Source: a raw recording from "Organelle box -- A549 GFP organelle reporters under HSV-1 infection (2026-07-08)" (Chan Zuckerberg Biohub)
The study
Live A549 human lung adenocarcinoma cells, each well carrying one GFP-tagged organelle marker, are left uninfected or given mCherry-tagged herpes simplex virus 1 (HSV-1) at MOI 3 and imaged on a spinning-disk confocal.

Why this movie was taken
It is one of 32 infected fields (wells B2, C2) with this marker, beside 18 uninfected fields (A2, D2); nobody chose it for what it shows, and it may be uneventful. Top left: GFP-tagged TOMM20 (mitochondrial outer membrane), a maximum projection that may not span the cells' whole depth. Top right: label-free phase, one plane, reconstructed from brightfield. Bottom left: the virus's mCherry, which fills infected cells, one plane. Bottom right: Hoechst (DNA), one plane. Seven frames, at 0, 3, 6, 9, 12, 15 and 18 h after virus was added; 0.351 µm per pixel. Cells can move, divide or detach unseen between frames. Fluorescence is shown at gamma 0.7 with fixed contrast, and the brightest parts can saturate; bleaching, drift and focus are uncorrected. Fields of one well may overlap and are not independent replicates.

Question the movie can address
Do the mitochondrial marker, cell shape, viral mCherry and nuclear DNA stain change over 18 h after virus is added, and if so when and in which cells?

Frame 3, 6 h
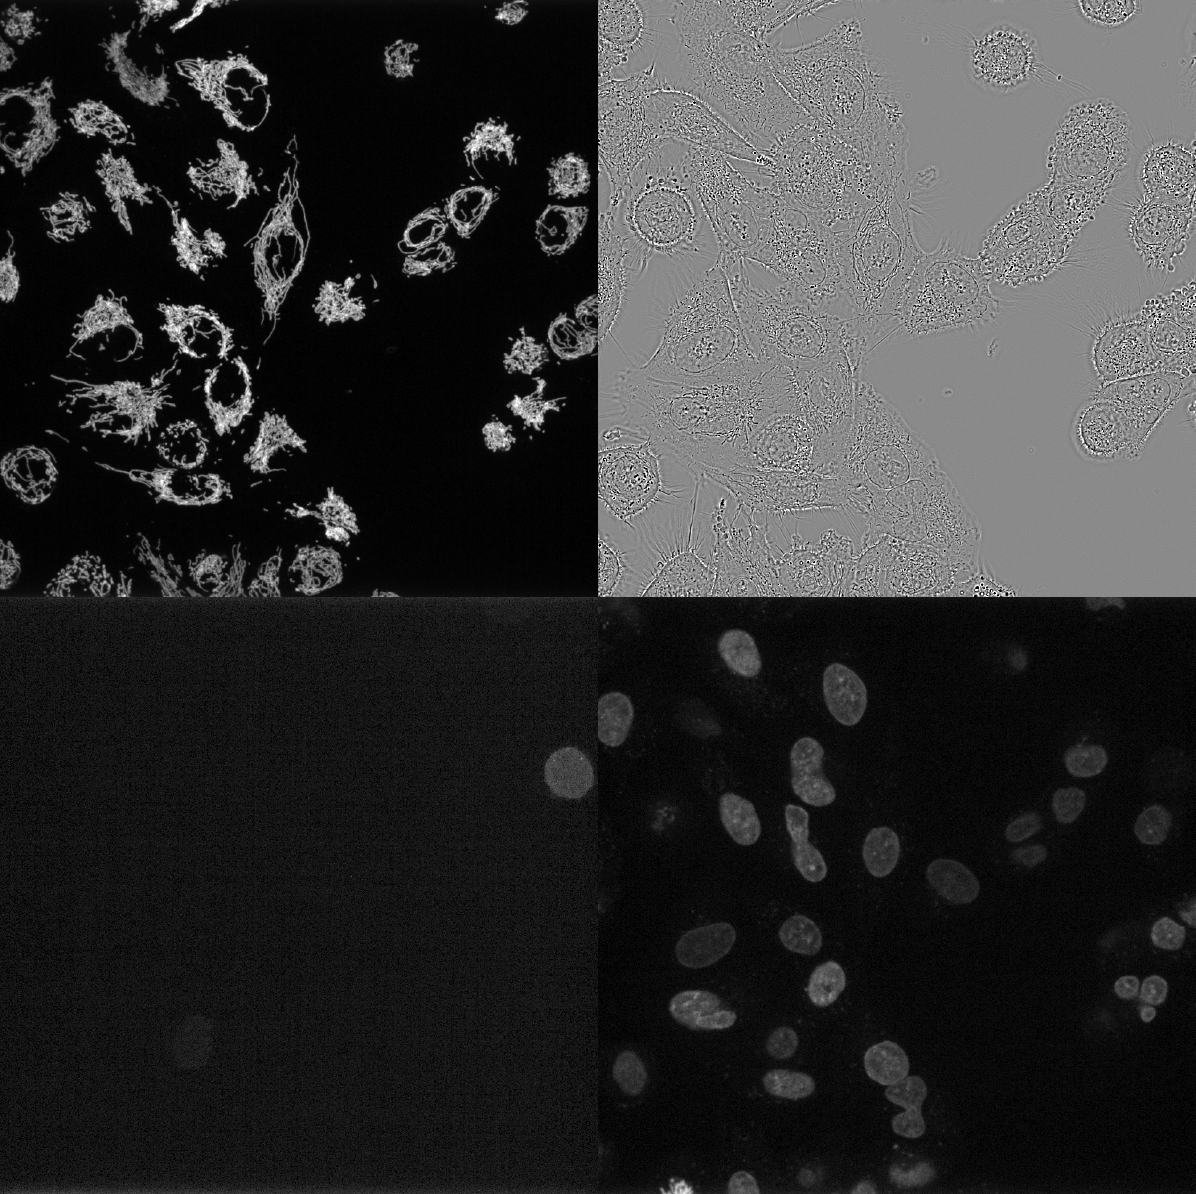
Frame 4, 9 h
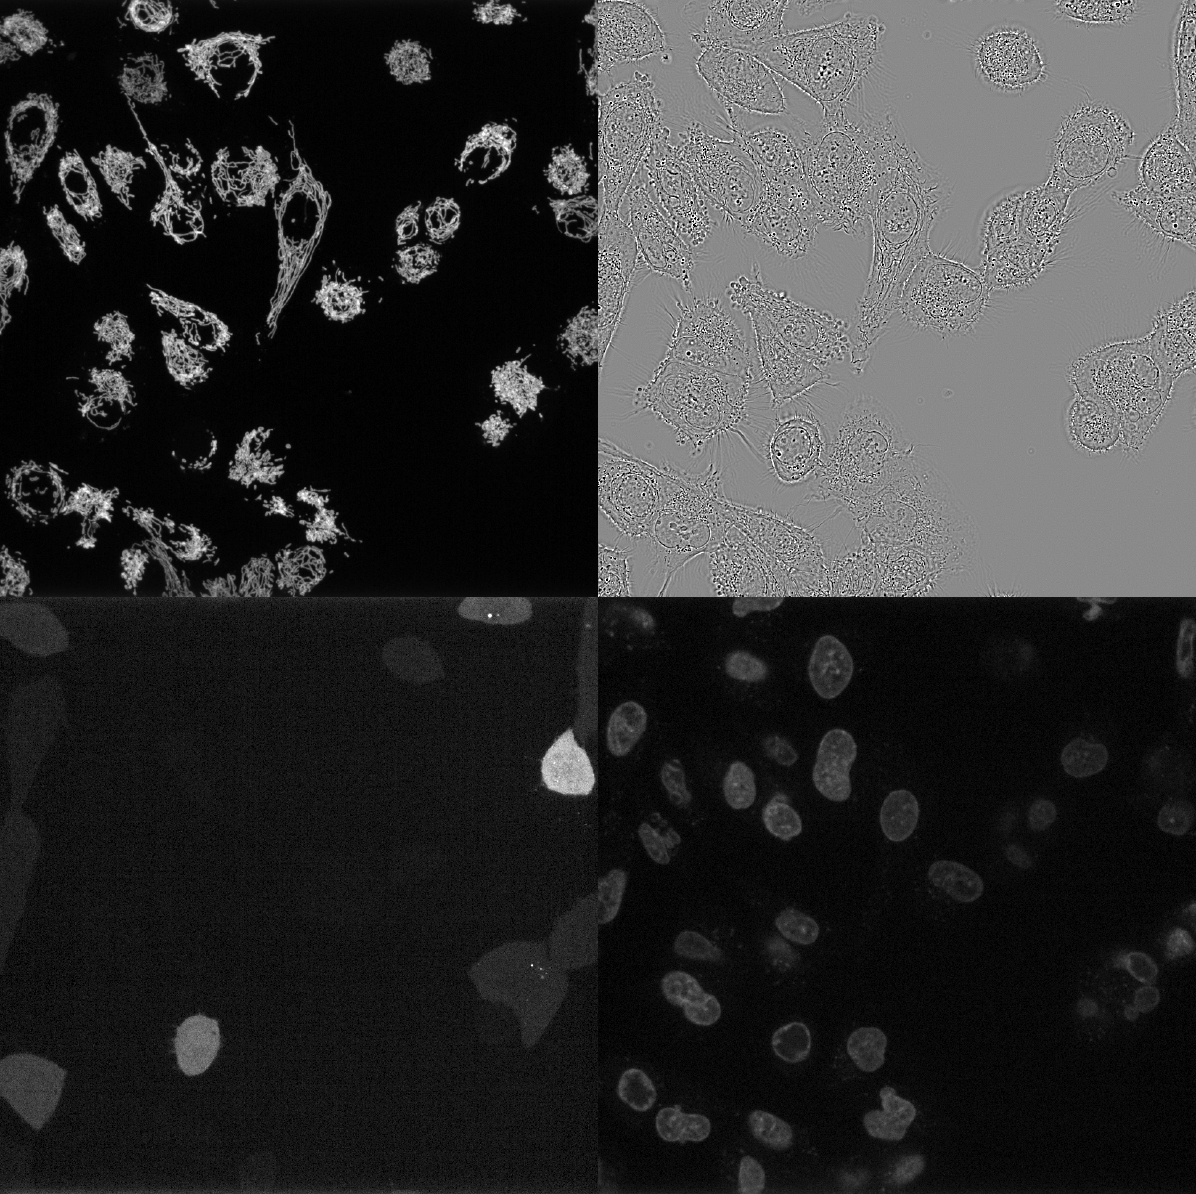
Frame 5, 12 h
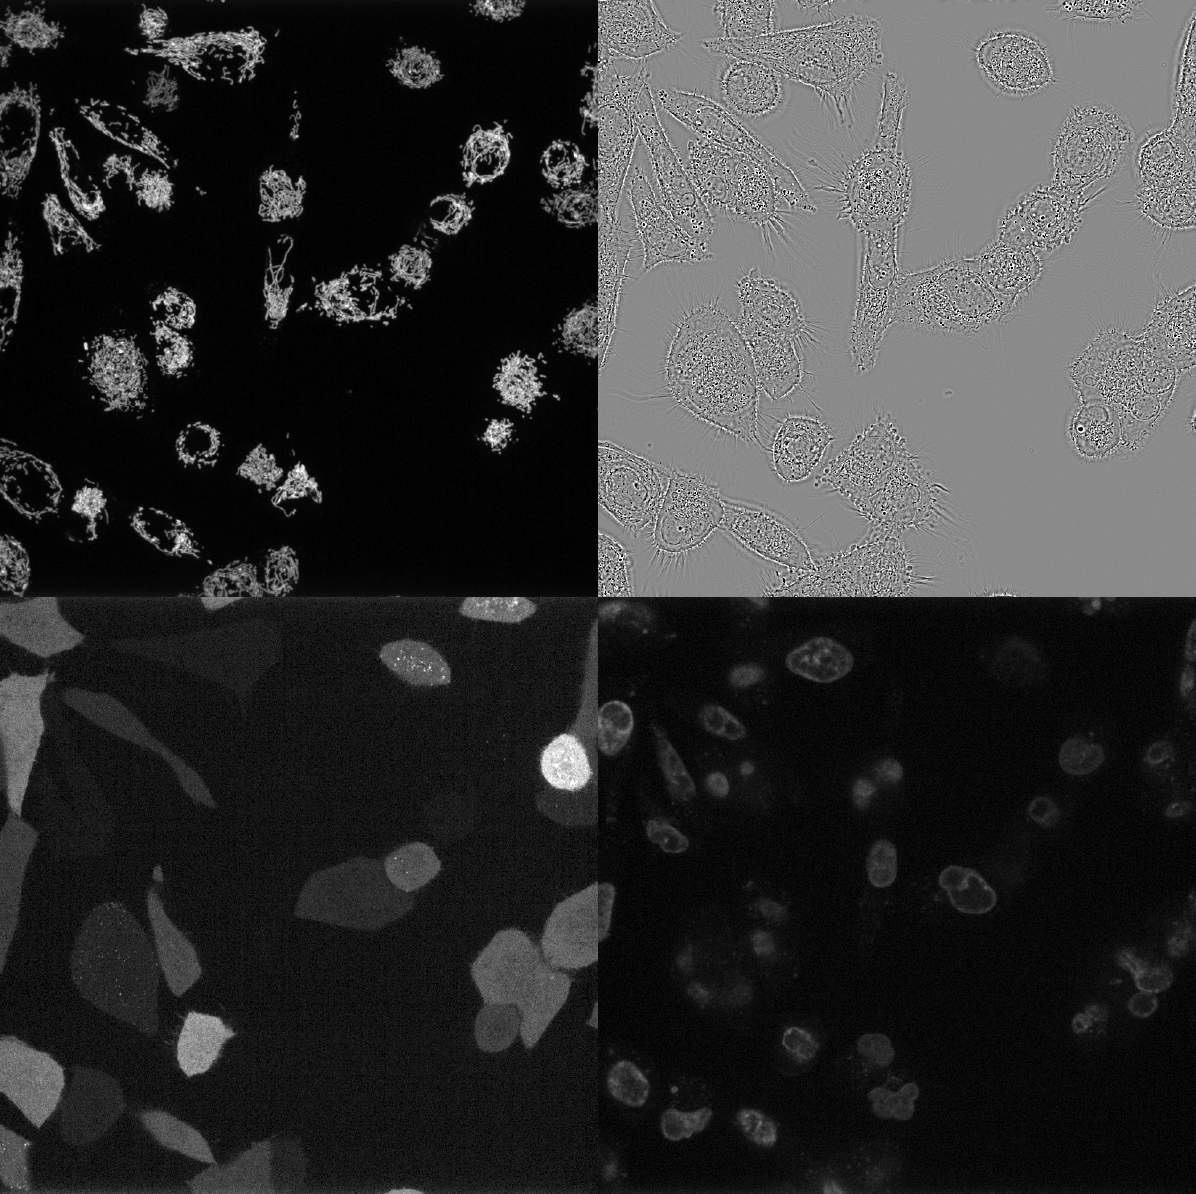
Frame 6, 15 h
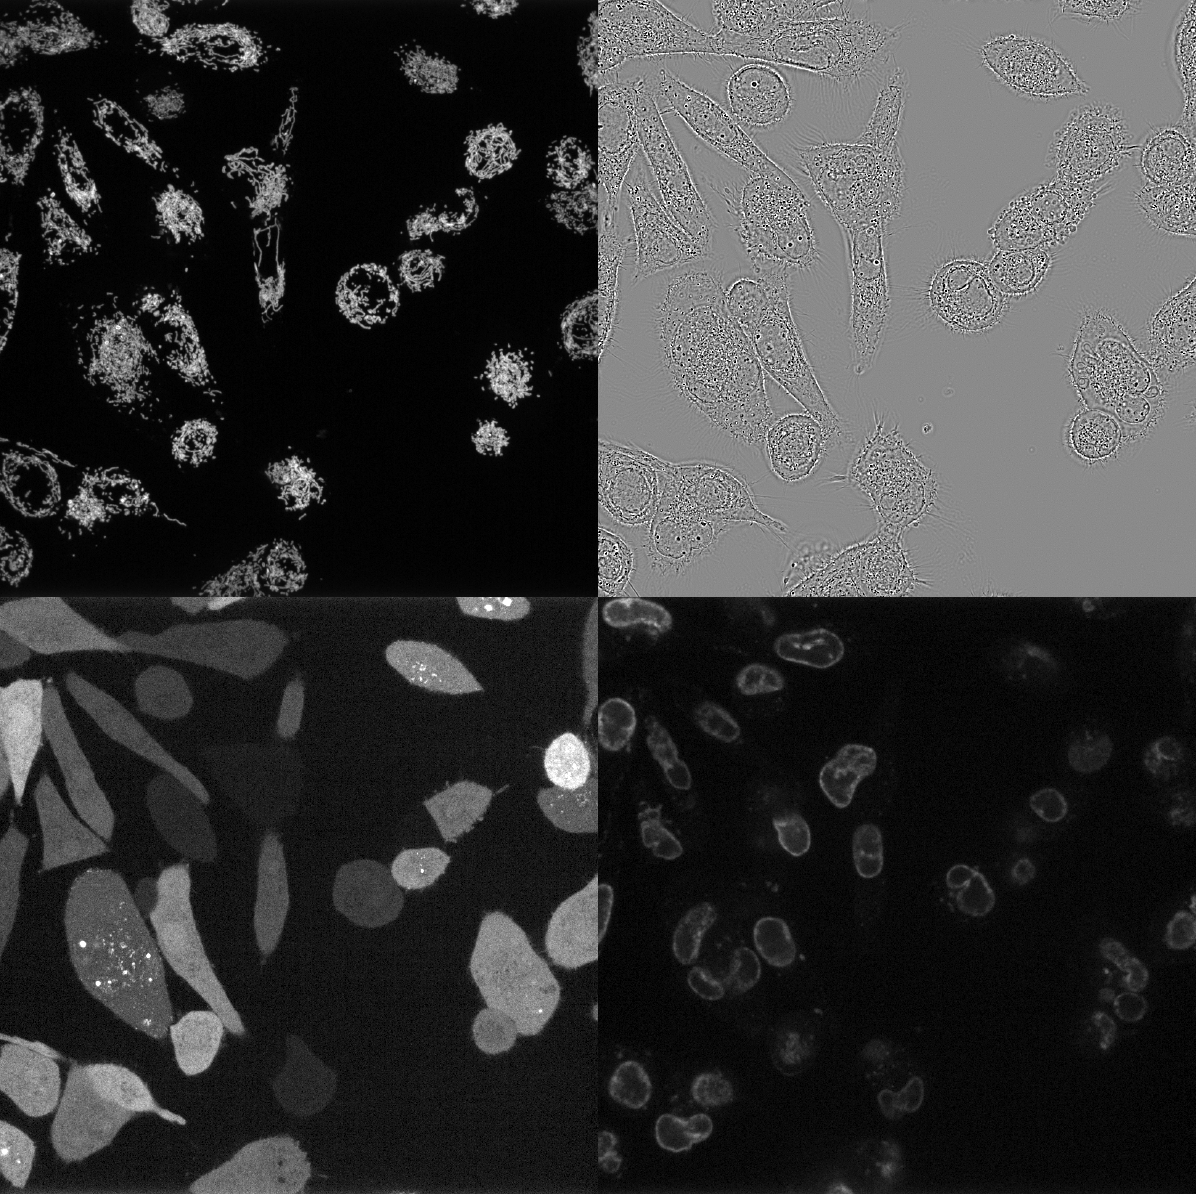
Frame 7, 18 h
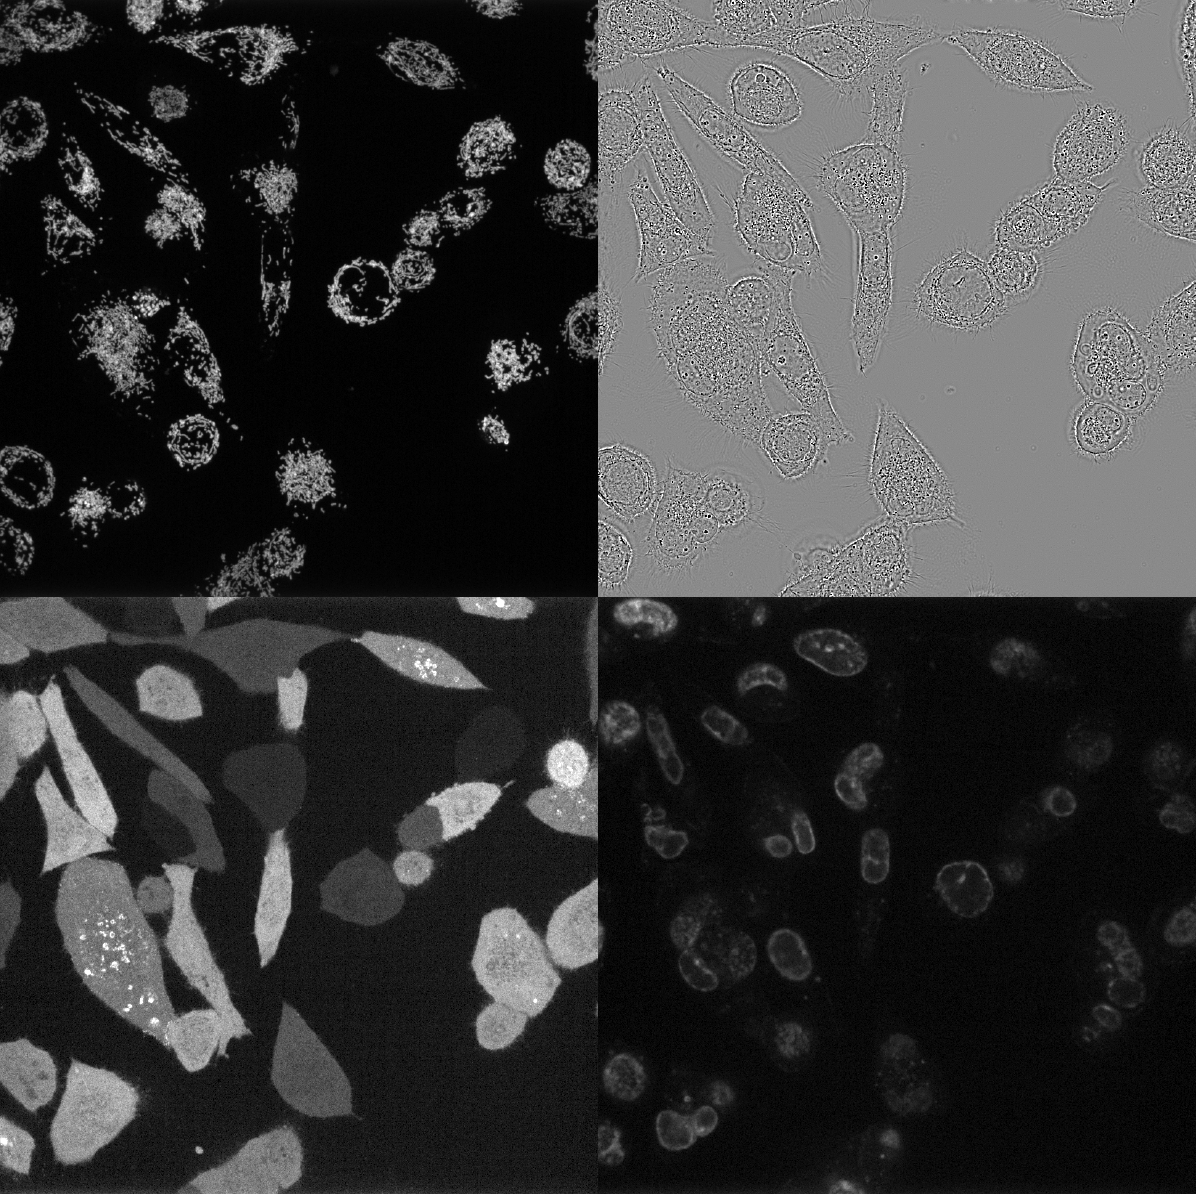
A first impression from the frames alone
Neighbours merge while their viral reporter is still absent or weak. Seen: two mCherry-negative cells with a clear border at 9 h become one outline with one mitochondrial mass and weak, even mCherry at 12 h. A second mCherry-negative pair does the same by 15 h. Known: HSV-1 gB, gD and gH/gL can fuse cells, and this usually follows glycoprotein display by an infected cell. Inference: fusion came before or alongside strong reporter output. Glycoproteins may have reached the surface before mCherry became visible, incoming virions may have bridged the cells, or the mCherry promoter may report late or weakly. Dilution into a larger volume could also keep mCherry low. Merging at 3 h spacing could instead be close overlap, although the shared outline, even mCherry and several nuclei favour a common cytoplasm.

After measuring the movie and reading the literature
Infected cells merge as viral reporter first appears
In six pairs of herpes-infected lung cells, two separate cells became one within the same 3-hour gap in which the virus's red marker was first clearly seen, so the films do not show whether merging or marker came first.

The test that the title needs, a merged cell seen with no reporter, fails: 0 of 6 merging pairs show it clearly. In each, two bordered cells in one frame are a single mCherry-positive outline when next clearly merged, three hours later. Which came first cannot be read from these films.

The merging itself looks real. In the main movie the lower-left pair merges between 9 and 12 h and the free-margin pair between 12 and 15 h. A third pair, at right, merges between 6 and 9 h. Two more occur in field B_2_15 and one in C_2_9, the other well. In 5 of 6, both partners had no detectable mCherry one frame earlier; in the sixth, one partner may have been faintly positive (4.8 units, about 4 SD). In the first merged frame the two sides agree within about 12%, whereas random cells at 12 h differ by a median 3.3-fold. The same profile shows steps at unfused borders.

Some measurements cut the other way. The free-margin pair keeps unequal mitochondrial brightness at 15 h (325 v 420) and evens out only by 18 h (349 v 337). One B_2_15 profile dips where another cell lies over it. Other pairs approach one mCherry level after both are already positive, so low reporter is not a condition; others overlap for hours without merging. C_2_5 gave no clear case. Two uninfected fields gave none, but borders there are hard to see.

Could imaging produce it? The GFP panel is a maximum projection, so stacked mitochondria can look like one mass. mCherry and phase are single planes, so their evenness and shared outline are not projection effects, though an oblique overlap outside the plane could hide. Gamma does not create the zeros, because background lies above black. Reduction in size blurs thin borders, and seven frames leave the moment of merging unseen.

The likely biology is ordinary: infected neighbours fuse through newly made viral glycoproteins at about the time a slow or weak reporter becomes visible. Fusion proper, glycoprotein display and reporter delay are untested; no membrane dye, surface stain, inhibitor or promoter information exists here. Entry-time virion fusion is unlikely at 6-15 h and MOI 3. The nearest paper I opened, PMC12499918, reports gK-mutant syncytia with genome replication blocked. What is left is a three-hour bracket for six pairs in A549 cells. Imaging every 5-10 min with a membrane dye would decide the order.

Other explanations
1. Fusion after mCherry onset, both inside the unseen 3 h: not excluded for any of the 6 pairs. D's lower cell may be weakly positive before merging.
2. One infected partner fuses with an uninfected or later neighbour, then mCherry is shared and diluted: not excluded, about 30% as contributor. It cannot explain zero before merging, only a low level after. In the o3b group a weakly positive cell (7-10 units) at 9 h merges with neighbours reading zero (levels 80-122 at 12 h, not flat).
3. Close overlap without fusion: about 10% for the six as a group. It happens: pairs B and the bright C_2_9 pair (~350-440,240-300) stay two overlapping cells.
4. Fusion-from-without by input virions: about 3-5%. Published examples occur in 0.5-3 h at high dose with a syncytial strain; these are at 6-15 h, MOI 3. No inhibitor test is possible here.
5. Failed division or pre-existing binucleate cells: explains some paired or lobed nuclei (before merging and in controls), not the loss of a border.
6. Imaging: see full report. Low reporter is not needed for merging: E and G go from a step to near-equal levels after both are positive (E 109/33 to 259/232; G 23/176 to 264/339, still unequal).

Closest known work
Nearest, opened in passages: PMC12499918. HSV-1 gK mutants form syncytia in Vero cells, apparently at entry, even with viral DNA replication blocked by foscarnet; EGFP was the marker for viewing. Same: fusion need not wait for genome replication. Differs: selected mutants, no per-cell timing of fusion against reporter in the passages read. Left as new: only a per-cell bracket (same 3 h interval, 6 of 6) in A549 cells.
PMC1779275 (passages opened): HSV-1 ANG path fuses CHO-nectin-2 cells without viral protein synthesis. Same: fusion without new viral protein exists. Differs: syncytial strain, high dose, much earlier.
PMC5676043 (word search only) and PMC6570482 (word search only): single-cell variability of HSV-1 infection; no fusion passage returned.
PMC8472851 (not opened, abstract): review of HSV-1 glycoprotein fusion.

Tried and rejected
Pair B as a merge: rejected, two levels at 15 h. Main field ~180,200: three cells pile up, but two mCherry levels are visible at 18 h, so not counted. C_2_9 ~250,510: multinucleate while mCherry-negative at 12 h, but its nuclear cluster was there at 6 h and no merge was seen. C_2_9 bright pair: border persists to 18 h. C_2_5 ~280,50: already one cell at 9 h. Nuclear counts as a fusion score: unreliable. My first background null for whole outlines returned no placements and was redone in a check. My first-pass statement that C_2_9 had no such merge was wrong; pair F was found on the closer look.

